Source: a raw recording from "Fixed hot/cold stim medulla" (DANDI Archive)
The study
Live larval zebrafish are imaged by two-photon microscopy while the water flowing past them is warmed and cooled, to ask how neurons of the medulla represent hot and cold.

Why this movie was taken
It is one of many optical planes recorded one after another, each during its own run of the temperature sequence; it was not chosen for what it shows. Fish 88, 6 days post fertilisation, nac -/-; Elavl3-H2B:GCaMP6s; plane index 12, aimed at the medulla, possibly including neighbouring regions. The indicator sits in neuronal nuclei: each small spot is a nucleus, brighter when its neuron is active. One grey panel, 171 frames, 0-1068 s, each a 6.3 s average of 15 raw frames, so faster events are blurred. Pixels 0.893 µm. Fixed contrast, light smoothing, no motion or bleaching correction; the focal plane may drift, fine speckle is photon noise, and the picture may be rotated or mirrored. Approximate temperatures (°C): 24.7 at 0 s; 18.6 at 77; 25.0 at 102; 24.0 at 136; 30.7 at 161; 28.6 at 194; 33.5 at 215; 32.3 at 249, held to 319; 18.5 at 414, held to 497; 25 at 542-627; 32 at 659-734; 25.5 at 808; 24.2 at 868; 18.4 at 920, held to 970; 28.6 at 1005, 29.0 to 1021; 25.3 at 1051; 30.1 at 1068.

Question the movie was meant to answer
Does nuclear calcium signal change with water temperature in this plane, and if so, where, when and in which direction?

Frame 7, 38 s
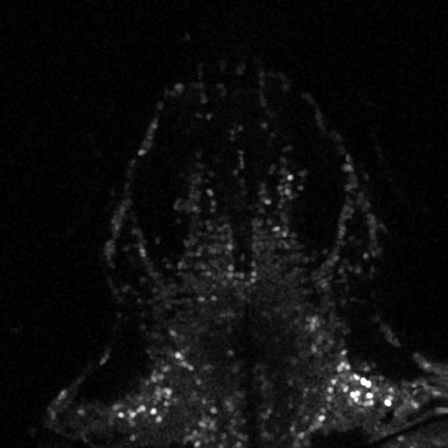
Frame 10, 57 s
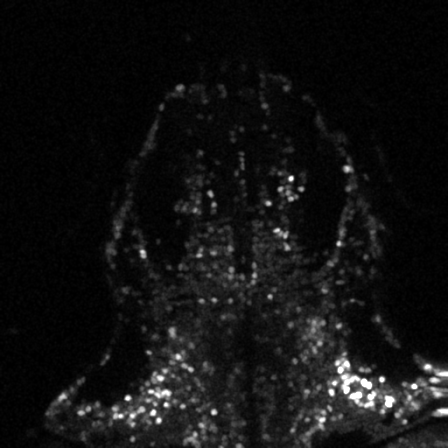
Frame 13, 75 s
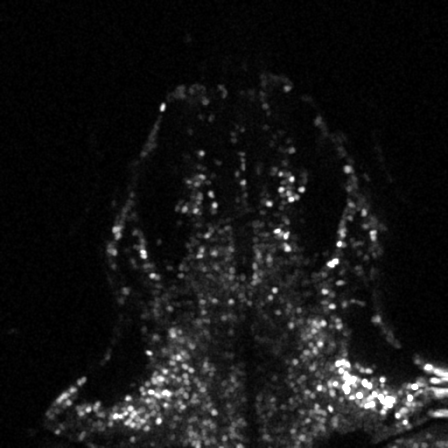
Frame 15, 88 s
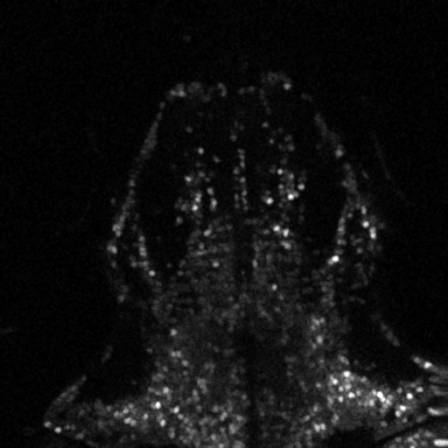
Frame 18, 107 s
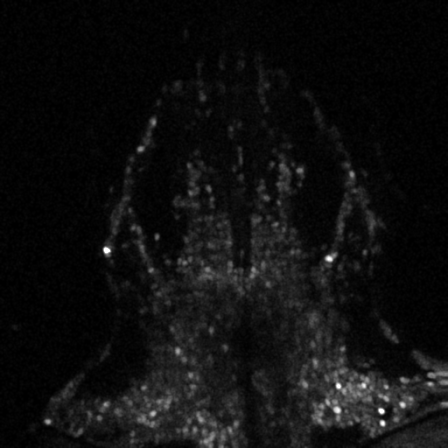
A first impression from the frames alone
Cooling activity appears to move outward along the flare, and the outer cells remain active longest. Seen: at 38 s and again at 358-364 s the bright nuclei sit mainly near the junction with the narrower hindbrain. By 75 and 390-408 s activity reaches farther laterally. In the later cold holds the junction end thins first, while lateral nuclei stay bright at 427-452 s and most clearly at 955-974 s. Inference: neurons ordered along the flare by latency, cold threshold or adaptation rate, or an early cooling-rate group handing over to a slower lateral one. The notes report lateral growth but not that the outer cells last longest. A tilted plane drifting with temperature could imitate this.

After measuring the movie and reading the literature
Cooling response spreads outward on one side
When the water cools, cells near the junction on one side of this one fish's hindbrain plane brighten first and outer cells join later, but outer cells clearly stay bright longer in only one of two cold holds, and no other recording checked repeats the pattern.

Main limits first: the pattern was not repeated in any of five other movies, the left flare lacks the late outward shift, and neither an adjacent plane nor a depth stack was available.

Within the right flare of this plane, the outward growth is there. The centre of above-baseline signal moves from 0.34 to 0.50 of the way along in the long cooling, 0.37 to 0.52 in the last and 0.38 to 0.42 in the first: three of three. Box and display ceiling do not explain it.

That outer cells last longest holds in one of two cold holds. In the long hold both ends peak and fade together. In the last, outer cells peak about 20 s later and at 954 s keep 76% of peak against 42%.

The focal plane drifts with temperature, and most outer recruitment in the long cooling coincides with drift. The last cooling is the better test. Frames 144 and 155 have similar depth outside the flare (correlation 0.96) and inside it (0.93), yet the outer-to-inner ratio rises from 0.35 to 1.42. Across about 30 nuclei, position predicted which were brighter late in three of three matched pairs (rho 0.42-0.61); on reanalysis of two pairs, one held (0.57, p=0.003) and one weakened (0.34, p=0.079). Equally spaced pairs outside the two long episodes reached 0.57 in none of 93. Matched frames in the long hold showed no effect (rho about 0.1, p=0.54).

The cause is untested. The shallow cooling gave the outer third 0.12 of its long-cooling response against about 0.4 for inner cells, which hints that outer cells need real cold. But the per-nucleus ratio is only a trend (p=0.23), and other movies show a lower outer ratio in only 4 of 10 sides. Individual right-side latencies are not graded, which speaks against a travelling wave.

The left side is mixed: outer cells rise later in the last cooling (rho 0.40, p=0.013), but respond more briefly. In other movies, later outer rise appears in 2 of 9, 5 of 10 and 6 of 9 sides, and significant per-nucleus effects split two outward and two inward of 40.

I read this as unevenly mixed cooling responses in one field, with focal drift exaggerating and possibly causing it. Separate adapting and absolute-cold channels are known in flies. The source paper was not found (a check and searches), so whether it maps this is unknown.

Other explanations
1. Tilted plane drifting with temperature. For: real drift, tracks temperature, coincides with outer recruitment in the long cooling; absent on the left and elsewhere. Against: matched frames 144/155 and 147/152; frame 126 (785 s, 27.5 degrees) resembles 144 and 155 within the flare (0.92, 0.91) yet its outer signal is 0.021 against 0.077 and 0.095. Frames 1 and 132 are poor local matches and are not used. Component and correlation scores cannot prove equal local depth. Sole cause about 0.35; contributor nearly certain.
2. Chance arrangement of a few differently timed cells in one field. For: about 30 nuclei, one fish, no replication. About 0.1 on its own; it also fits the 'mixed' reading.
3. One response type, outer cells delayed about 20 s with equal decay. Fits the long hold; not separable from a threshold with slow nuclear calcium. About 0.07.
4. Saturation or gamma. A below-ceiling binary measure and dF/F agree. About 0.05.
5. Wave or hand-over through connections. No direct evidence; right-side latencies are not graded. About 0.03.

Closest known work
Nearest opened: PMC10624821 (passages): Drosophila projection neurons include non-adapting cells that scale with absolute cold and fast-adapting ON cells. Same: separate change and cold-level channels. Different: fly, cell types identified, no position along a vertebrate hindbrain.
PMC5392520 (passages): mouse cold fibres, some sustained, some fading in the cold, with different thresholds; peripheral, no map.
PMC9358291 (abstract only): Drosophila larval cold neurons give a rate-dependent peak and then a steady state.
Left as new, if real: an inner-to-outer arrangement in the flared part of larval fish hindbrain. No zebrafish cooling map turned up in ten searches, in openly licensed titles and abstracts only.

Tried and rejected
Smooth latency gradient: right-side per-nucleus half-rise and half-decay not significant. Longer outer activity as a rule: fails in the long hold. Replication: plane 4 added and the per-nucleus test run in all five other movies, 2 outward and 2 inward of 40. Frames 1 and 132 as warm depth controls: dropped, local similarity 0.53-0.76 for frame 1 and 0.76-0.87 for frame 132 against the cold frames 66, 144 and 155. Duplicate frames: none (smallest difference 3.4 grey levels). Could averaging or excerpting have made it? Frames average 15 raw frames (6.3 s), smoothed, with no motion correction: this can blur lags of one frame (the first cooling) and mix depths, but not by itself make a 19-38 s order. The 8-bit ceiling hides inner peaks. Right-edge streaks are stretched; a box ending at column 415 gives the same direction. Depth drift in the single plane remains the main way the raw data could mislead.

